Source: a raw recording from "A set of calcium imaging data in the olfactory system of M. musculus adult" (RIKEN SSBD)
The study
The dataset uses in vivo two-photon GCaMP imaging at several stages of the adult mouse olfactory system to compare activity during nasal airflow (natural breathing, artificial sniffing or continuous flow) and during odors.

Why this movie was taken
It is one trial of many in a series on mechanosensory (airflow) responses, not selected for its content. It films olfactory sensory neuron cell bodies in the olfactory epithelium; the site and an unnamed odor are inferred from a folder name. GCaMP (variant not recorded) brightens when calcium rises. Artificial sniffing is inferred at one cycle per 0.6 s. Stimulus times are not recorded; odor onset is estimated at about 49 s from other evidence in the series, so it is uncertain here. Both panels show the same 509 x 24 µm strip (0.66 µm per pixel). Top: fluorescence in gray, lightly smoothed. Bottom: dF/F against the mean of 42-47 s, blurred by 3 µm: black no change, red to yellow to white increases, blue to cyan decreases. There are 282 frames, 0.106 s apart, each the mean of 3 scans, covering 30.0 to 59.8 s of a 60 s recording. There is no motion or bleaching correction, and airflow may move the tissue.

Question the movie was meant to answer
Does fluorescence in the sensory neuron cell bodies change during artificial sniffing or the probable odor period, and if so, where and when?

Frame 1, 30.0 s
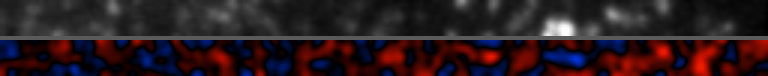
The olfactory sensory neurons here are probably at or near resting activity, with no coordinated calcium response across the strip. Each neuron sends a dendrite to the nasal surface, where its cilia carry usually one type of odorant receptor, and an axon to the olfactory bulb. In work elsewhere, odor binding raises cAMP through Golf and adenylyl cyclase III, opening CNG channels; calcium entry then gates chloride channels that deepen the depolarization. Spikes open voltage-gated calcium channels in the cell body, so somatic GCaMP mostly reports firing. Some of these neurons also respond to airflow pressure, apparently through the same cAMP cascade, so each sniff could drive them without odor. The trial tests this with probable artificial sniffing, then an odor near 49 s.

GCaMP reveals scattered, mostly dim cell bodies and one very bright cluster. That cluster could have high resting calcium, stronger expression, or unhealthy cells; brightness alone cannot say. It is no more active than in the later reference period, and part of it is slightly dimmer. Elsewhere, weak increases and decreases intermingle without outlining individual cells, as expected from noise and small tissue shifts. The increases predominate toward one end, where the strip is about 5% above reference; movement of the epithelium with a sniff could do this, and one frame cannot separate movement from sniff-locked firing.

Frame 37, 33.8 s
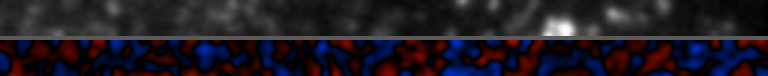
The sensory neurons stay near their reference calcium level over these 3.8 s, with no cell body showing a response of its own. A burst of spikes should light up a soma-sized patch and fade over several frames as the cell clears calcium and GCaMP releases it. Instead, the whole strip brightens and dims together about every 0.6 s, by about 2% either way, with high points near 30.0, 30.6, 31.2, 31.8, 32.4, 33.1 and 33.6 s. The swing is larger in the brightest cluster and beyond it, so increases there can give way to decreases within 0.3 s, as after 33.1 s. Averaged over each sniff, the cluster stays within about 1% of reference.

The period matches the inferred artificial sniff, so sniffing is probably already under way and pressure is probably moving the epithelium slightly through focus. Cells and dim tissue swing in step, which fits movement better than firing.

This does not rule out airflow sensing. If sniffing continues through 42-47 s, slow GCaMP could blend repeated responses into a plateau that the reference would cancel.

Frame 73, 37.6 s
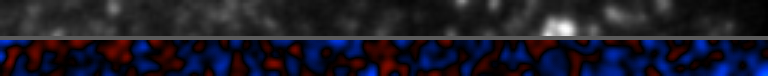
The sensory neurons still show no convincing calcium response, so any spontaneous or sniff-driven firing remains below what this strip resolves. In other recordings, spontaneous activity varies between these neurons, and low activity leaves them dim at rest (PMC9354957); unliganded receptors can sporadically activate the cAMP cascade. Sparse spikes of that kind would add little calcium to a cell body and could be lost in this noise.

The shared 0.6 s swing continues through every cycle. Decreases beside the brightest cluster and toward the dim end at 35.1, 35.7, 37.0 and 37.6 s are its low points, and increases return there between them, as at 36.7 and 37.2 s. Averaged over whole sniffs, that tissue is within 1% of reference, so neither suppression of firing nor a lasting focus shift is needed.

The cell bodies keep their shapes while they brighten and dim together. Slight movement with each pressure cycle remains the likelier cause; a sniff-locked calcium signal would probably differ between neurons with different receptors.

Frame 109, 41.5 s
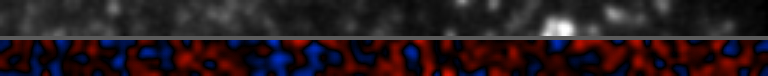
The sensory neurons hold their resting calcium level, and no cell body gives a clear response. The strip keeps swinging with the sniff period: increases predominate at 39.0, 39.7, 40.2, 40.8 and 41.5 s, strongest toward the dim end, and decreases at 39.4, 40.1, 40.6 and 41.2 s. Averaged over whole sniffs, the tissue lies less than 1% above reference, so the cells are not gaining calcium from one sniff to the next.

Weak shared activity could still hide in so small an offset: somata are densely packed, and out-of-focus light from many slightly active neurons could blur across the strip. If airflow drove the swing through the cAMP cascade, however, I would expect some cells to lead or lag, since mechanosensitivity elsewhere varies with the receptor expressed. Here somata and the dim background rise and fall in step. Pressure-driven movement through focus is more likely, perhaps with a small contribution from blood volume and so light absorption.

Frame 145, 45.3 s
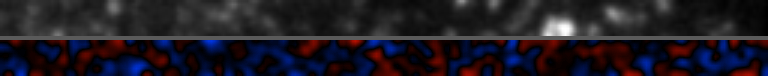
The sensory neurons show no resolved calcium response, and the only organized change is the swing shared with each sniff. Increases prevail near 42.0, 42.6, 43.3, 43.9, 44.4 and 45.1 s and give way to decreases between them, in dim tissue as well as somata. By 45.3 s the strip is falling again, with decreases over much of it away from the brightest cluster.

Somatic calcium must be pumped out or taken into stores, and GCaMP must then release it; in other recordings, odor responses in these cell bodies usually take seconds to fade. A signal that reverses across the strip within about 0.3 s and leaves no decaying tail in any soma is therefore more likely movement through focus than firing.

From 42 s these moments belong to the reference itself, so steady sniff-driven firing would be subtracted. Near-zero average change here means stable calcium, not silent neurons.

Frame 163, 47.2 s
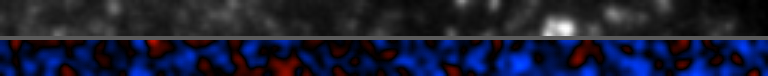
The strip of sensory neurons still ripples at the inferred sniff period, without a calcium response in any particular cell. Increases predominate at 45.6, 46.2 and 46.9 s and decreases at 45.9, 46.5 and 47.2 s, making three cycles of about 0.6 s with strip-wide swings of roughly 2-4%. The ripple crosses dim background as well as somata, but unevenly: it is larger in several bright somata and around the cluster, and a few small spots move the opposite way.

Airflow pressure probably shifts the epithelium slightly through the focal plane on each sniff, which brightens structures moving into focus and dims others. Sniff-locked firing could contribute, but calcium clearance and GCaMP unbinding rarely let somata swing fully within 0.3 s, and cells with different receptors would hardly share one phase. Elsewhere, odorless airflow does entrain the axon terminals of these neurons (PMC7378796), so a small calcium component cannot be dismissed. Heartbeat is an unlikely source, because the period stays at 0.60 s and two other trials of this strip ripple at the same phase of the recording clock, as only a timed airflow would.

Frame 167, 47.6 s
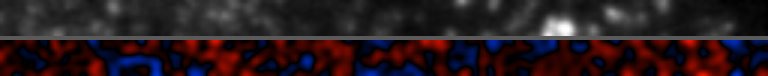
The sensory neurons pass through another swing of the shared ripple, still with no soma giving its own calcium response. Decreases prevail at 47.2 s and, more weakly, at 47.3 s. Increases take over by 47.4 s, strongest around and beyond the brightest cluster, then weaken there by 47.5 s but still predominate at 47.6 s. This timing continues the 0.6 s rhythm for another cycle.

The switch takes about 0.1 s. Fast GCaMP variants can brighten that quickly, so the rise alone does not exclude a sniff-locked burst. Such a burst should leave somata bright for longer, however, whereas the strongest increase falls substantially by the next frame and covers dim tissue between cells. Pressure-driven movement of the epithelium through focus remains the likelier cause, with the quick upswing and slower return probably following each sniff's pressure change. The change precedes the estimated odor onset and matches the earlier cycles, so it is probably not an odor response.

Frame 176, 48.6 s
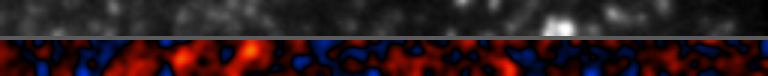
A few sensory neurons now begin a real calcium response, the first in this movie to stand out by cell. Between 48.2 and 48.5 s, two roughly soma-sized patches brighten among the crowded dim cells far from the brightest cluster. Both strengthen to about 25% above reference by 48.6 s, when one cell body also looks slightly brighter in raw fluorescence and weaker increases spread around them. Near the brightest cluster, two neighboring spots rise in turn, one leading at 48.5 s and the other at 48.6 s, so more than one cell may be starting there.

The shared ripple falls at 47.8-47.9 s and rises at 48.0-48.2 s. By 48.5 s decreases return around and beyond the brightest cluster while the two patches climb, so focus movement alone explains them poorly.

Odor is the likeliest cause: a minority of neurons responding together fits selective receptors, with firing opening somatic calcium channels. The estimated onset near 49 s may be slightly late. In two other trials of this strip the same cells start within about 0.1 s of this time, so coincidental spontaneous firing is very unlikely. A timed change in airflow could still be involved; persistence over seconds would favor odor.

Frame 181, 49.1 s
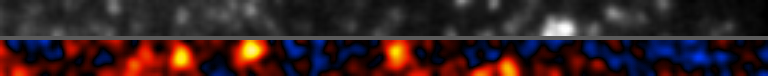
A set of sensory neurons is now in a clear calcium response that builds rather than flickers. The first two somata brighten through 48.9 s; one then roughly holds while the other strengthens to about 60% above reference at 49.1 s. A soma-sized patch in the dim tissue between them and the brightest cluster emerges at 48.7 s, wavers at 48.9 s, then climbs to 49.1 s. Two neighboring cells near the cluster, the elongated patch in the crowded region and a soma at its far end are rising too. Within the cluster itself, a small patch at the strip's cut edge rises by about 14%, so one bright cell there is probably joining.

These cells climb while decreases return across much of the strip beyond the cluster, so shared movement cannot explain them. Repeated spikes are probably admitting somatic calcium faster than it is cleared, with GCaMP kinetics smoothing the rise. All start within about 0.4 s, less than one sniff, as expected if one stimulus reaches them together; small differences in onset could reflect receptor affinity, odor access or noise. Most other neurons show no clear response, which fits receptor-selective odor activation better than a general airflow effect.

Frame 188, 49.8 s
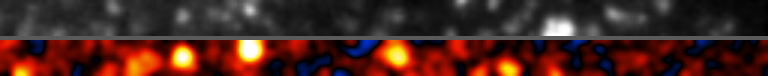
The responding sensory neurons are still building their calcium responses, so entry continues to outpace clearance in most of them. The strongest soma nearly reaches the top of the dF/F display by 49.2 s, but its raw fluorescence keeps climbing, by about half over the next 0.6 s once each sniff is averaged. Its first partner, the far-end soma and the elongated patch also gain. The cell in the dim tissue dips at 49.3 and 49.6 s but is well above its earlier level by 49.8 s. Near the brightest cluster, the first responder has already leveled off while its neighbor still rises, and the patch at the cluster's edge gains slowly.

The shared ripple continues, with broad increases at 49.2 and 49.8 s and decreases beyond the cluster at 49.5-49.6 s, so each cell's rise is stepped by it. The somata outlast those swings. Continued firing probably feeds the rise, although slow GCaMP could bridge gaps between bursts.

The ripple keeps its rhythm while these cells respond, suggesting that the sniffing itself has not changed and that something was added to the air. This strengthens the odor interpretation, but a selective effect of airflow is not excluded.

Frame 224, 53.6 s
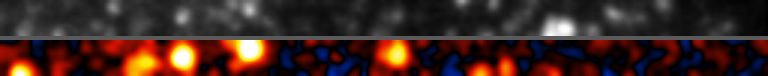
The responding sensory neurons pass their calcium peaks in this interval, each on its own course. Near the brightest cluster, the first responder levels off early and tops out near 50.7 s. The strongest soma and the one in dim tissue peak near 51.1-51.4 s, the elongated patch near 52 s, and the crowded-region neighbor and far-end soma around 52-53 s. By 53.6 s the strongest soma has lost about a fifth of its peak rise in raw fluorescence, which its saturated dF/F hides; the elongated patch has lost over a quarter, and the dim-tissue soma and first near-cluster responder more than a third. The crowded-region neighbor, far-end soma and second near-cluster cell are nearly level. The patch within the brightest cluster peaks about a quarter above reference in dF/F, so that cluster contains a responder, although its other lobe barely changes.

Calcium entry must have exceeded clearance up to each peak; afterward, firing probably weakens at different rates. Adaptation could do this: elsewhere, calcium-calmodulin desensitizes CNG channels and phosphodiesterase removes cAMP. The ripple stays near 6-7% of brightness in the strongest soma, as before the response, so it scales with light as movement would. Most other neurons remain unresponsive.

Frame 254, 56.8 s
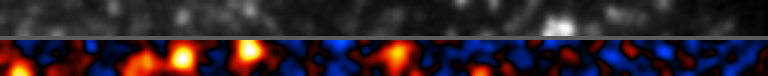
The responding sensory neurons are slowly losing their calcium signal, so clearance is probably outpacing entry. Averaged over each sniff, the strongest soma loses about a quarter of its remaining rise between 53.6 and 56.8 s, when its saturated dF/F core also shrinks. The far-end soma and the crowded-region neighbor lose about a fifth to a quarter, and the elongated patch about a third. The soma in dim tissue falls until about 55.8 s and then roughly holds. Near the brightest cluster, the first responder loses about half and sinks into the ripple at 56.8 s, though its sniff average is still above reference, while its neighbor stays distinct. The patch within the cluster also fades.

Decreases across much of the strip at 56.3 and 56.8 s are low points of the shared ripple, since increases return at 56.4 s between them. They exaggerate the last drop, but the decline in sniff averages is real.

Odor may have ended, leaving calcium pumps and slow GCaMP unbinding to set the decay; adaptation to continuing odor could look similar. The cells share no break that would mark odor offset, and without a stimulus record the movie cannot separate these.

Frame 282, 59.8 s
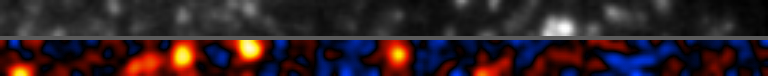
The responding sensory neurons keep losing calcium signal slowly, but six remain clearly above reference when the recording ends, and the first near-cluster responder and the patch within the brightest cluster remain faintly so. The apparent rebound of the strongest soma and its crowded-region neighbor by 58.3 s is the shared ripple sampled near a high point, not renewed firing: dim tissue rises too, and their sniff averages never recover. The first and last moments lie about five sniffs apart, near the same phase, and across them the strongest soma, its neighbor and the far-end soma each lose roughly a quarter of their remaining rise. The elongated patch loses less, and the dim-tissue soma very little.

The strongest soma has taken about 8 s to lose half of its peak, slower than GCaMP unbinding alone would usually allow. Lingering odor, slow calcium clearance or continued but adapting firing must therefore prolong it. Overall, a sparse set of neurons responded from about 48.3-48.5 s, probably to odor. Most never clearly did, including one lobe of the brightest cluster, and no soma showed a separable sniff response, though steady airflow-driven firing would be hidden by the reference.

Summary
Each olfactory sensory neuron usually expresses one odorant receptor. In other work, receptor activation raises cAMP, opens CNG channels and triggers spikes that admit calcium into the cell body, where GCaMP reports it. Some neurons also sense airflow pressure through this cascade.

From 30 to about 48 s, no soma gave a response of its own. The whole strip rippled at 0.60 s from the first frame to the last, by about 2% on average and up to roughly 6% in some somata, all nearly in phase; this was probably sniff-driven tissue movement. From 48.2-48.5 s, two somata in the crowded region brightened, and the other responders followed within about 0.4 s. Signals peaked between about 50.7 and 53 s, when calcium entry had outpaced clearance, then declined at different rates. The strongest soma took about 8 s to lose half its peak, and dips such as that at 56.8 s were low points of the ripple. At 59.8 s, six sites remained clearly elevated and two faintly. Most other neurons never clearly responded.

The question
Partly answered. Fluorescence clearly rises in about eight sites during the probable odor period. They lie mainly in the crowded region and at its far end, with one in dim tissue, two near the brightest cluster and one within it at the strip's cut edge. The 47.6 s frame shows none of these responses, 49.8 s shows them established and still building, and 59.8 s shows incomplete recovery. Selectivity, persistence and an unchanged sniff ripple favor odor, and two other trials repeat the same cells at the same time. Without stimulus times or an odor-free control, selective airflow activation is not excluded. During artificial sniffing, fluorescence does change every cycle, locked to the recording clock and so not to heartbeat. Its shared phase and its scaling with brightness in the strongest soma favor movement over calcium, but movement is uncorrected and the 42-47 s reference would hide a steady airflow response.

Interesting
1. Responders started almost together but peaked and decayed differently; near the brightest cluster, one leveled off early and lost most of its signal while its neighbor, which started within about 0.2 s, held on. Receptor affinity, odor access or adaptation could explain this. Confidence is high that the courses differ, low about why. Trials across concentrations, with receptor identification and a recorded odor offset, would test it.

2. The brightest cluster was not wholly silent: a patch at its cut edge rose by about a quarter and followed the responders' time course, while its other lobe changed by only a few percent. The quiet lobe could express another receptor, or have high resting calcium, heavy expression or poor health. Confidence in the edge response is fairly high, since it recurs in two other trials, though its cell lies partly outside the strip. A taller field, an odor panel, forskolin and a calcium-independent reference fluorophore would help.

3. No neuron was visibly suppressed. Odor can suppress some sensory neurons elsewhere, and in other work such inhibition was harder to detect in cell bodies than in glomeruli (PMC7335155). Here the widespread decreases, as at 56.3 and 56.8 s, were ripple low points, and tissue beyond the cluster averaged over each sniff stayed at or slightly above reference. Confidence is moderate, because dim cells with little resting calcium have little signal to lose.

